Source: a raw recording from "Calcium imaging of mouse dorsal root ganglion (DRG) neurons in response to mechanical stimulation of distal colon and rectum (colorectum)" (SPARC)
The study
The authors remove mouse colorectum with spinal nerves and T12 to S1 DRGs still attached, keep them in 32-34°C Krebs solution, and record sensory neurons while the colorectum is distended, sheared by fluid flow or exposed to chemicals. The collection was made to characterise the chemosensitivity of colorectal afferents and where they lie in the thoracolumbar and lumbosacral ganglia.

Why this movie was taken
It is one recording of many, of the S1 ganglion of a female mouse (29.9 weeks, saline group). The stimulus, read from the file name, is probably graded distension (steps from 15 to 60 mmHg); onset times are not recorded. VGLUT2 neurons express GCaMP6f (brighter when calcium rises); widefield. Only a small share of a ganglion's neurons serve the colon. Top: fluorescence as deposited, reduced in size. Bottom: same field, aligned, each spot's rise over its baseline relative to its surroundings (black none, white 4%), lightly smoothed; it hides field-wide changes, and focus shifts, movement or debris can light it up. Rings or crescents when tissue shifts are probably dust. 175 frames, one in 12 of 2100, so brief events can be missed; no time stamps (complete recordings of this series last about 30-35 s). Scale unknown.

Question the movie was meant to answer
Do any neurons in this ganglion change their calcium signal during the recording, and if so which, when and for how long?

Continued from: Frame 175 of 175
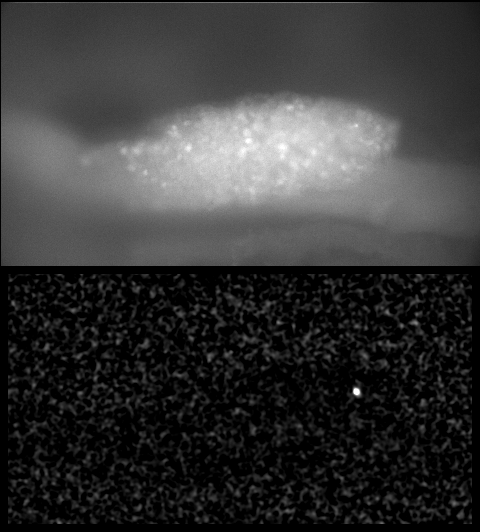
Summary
The S1 ganglion houses sensory neurons whose spikes, begun at peripheral endings, can invade the soma and open calcium channels, brightening GCaMP6f until calcium is cleared. Times assume the usual recording length, about 0.19 s per frame.

For about the first 7 s the resolved somata stayed at rest. Two neighbours near the blunt end then changed. The one nearer the convex margin flashed at about 7 and 9 s and held a weak glow from about 11 to 12.5 s; the deeper one rose slowly from about 8 s, peaked near 10 s and was gone by about 13 s. From about 17.5 s the marginal neuron, the same cell, loaded strongly, reaching about 7-8% above its surroundings near 21 s. It then lost and regained signal irregularly, with dips near 22, 24, 25 and 27 s, a steadier high stretch at about 28-30 s, a trough near 31 s, and its strongest level, about 10%, at the end. In a similar preparation one spike adds 3% or more and clears in 1-2 s (PMC6513768), so this may be irregular firing at only about one event per second. Movement does not explain the dips: the ganglion held still through most of them and neighbouring somata did not follow. The broad patch crossing at about 24-26 s was probably debris, and the recurring thin crescents dust. Most resolved neurons never responded detectably.

The ganglion itself was displaced four times, by growing amounts, for about 4.6 s each, starting near 4.5, 10.5, 16.5 and 23 s. This matches graded distension in four 5 s steps (PMC6513768), so the filling colon probably tugged on its nerve. A second recording of this ganglion shows the same four shifts; two shear recordings checked move in other patterns.

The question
Largely answered. One neuron near the blunt end clearly changes: frames 37-47 and 56-66, then 92-163 and 165-175, with its last offset unseen. Frames 111, 122, 137, 154 and 173-175 show it best. One deeper neighbour probably changes between about frames 44 and 66 (frame 54 is best). If the shifts mark the steps, the main cell was quiet before each of the first three and lit about 2.5, 0 and 0.8 s into them. It then kept firing between the third and fourth and fired most after the last, so its time on and off the steps does not differ overall. In the second recording of this ganglion, a cell at the same place fires before the first shift, is strongest in the second step and is nearly silent in the two largest. Ongoing irregular firing, perhaps modulated by stretch, therefore fits better than faithful coding of pressure. Brief, deep or field-wide responses cannot be excluded.

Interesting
1. The clearly active neuron is inconspicuous at rest, while many bright somata stay silent. It may combine low resting calcium or modest GCaMP6f expression with strong spike-driven entry. The contrast is fairly sure, its cause a guess. Confocal imaging, with saturating calcium at the end to gauge expression, would test it.

2. The tissue shifts may give the missing stimulus times. I am fairly sure they mark the four steps, because cadence and grading agree in two recordings. Recording pressure with the images would test it; every distension file could then be re-read for threshold.

3. The same cell may fire with or without distension and strongest after it. It could be spontaneously active, or show an afterdischarge. Contractions are a less likely drive if the bath held nifedipine, as in this group's published preparation (PMC6513768). Recordings without distension, and repeats with cutting of the pelvic nerve between colon and ganglion, would separate firing begun in the gut from firing begun in the nerve or soma.

4. Two neighbours lit within seconds of each other, but only one went on. Clustering of colonic afferents is a low-confidence idea with two cells; retrograde tracing from the colorectum across several S1 ganglia would test it.

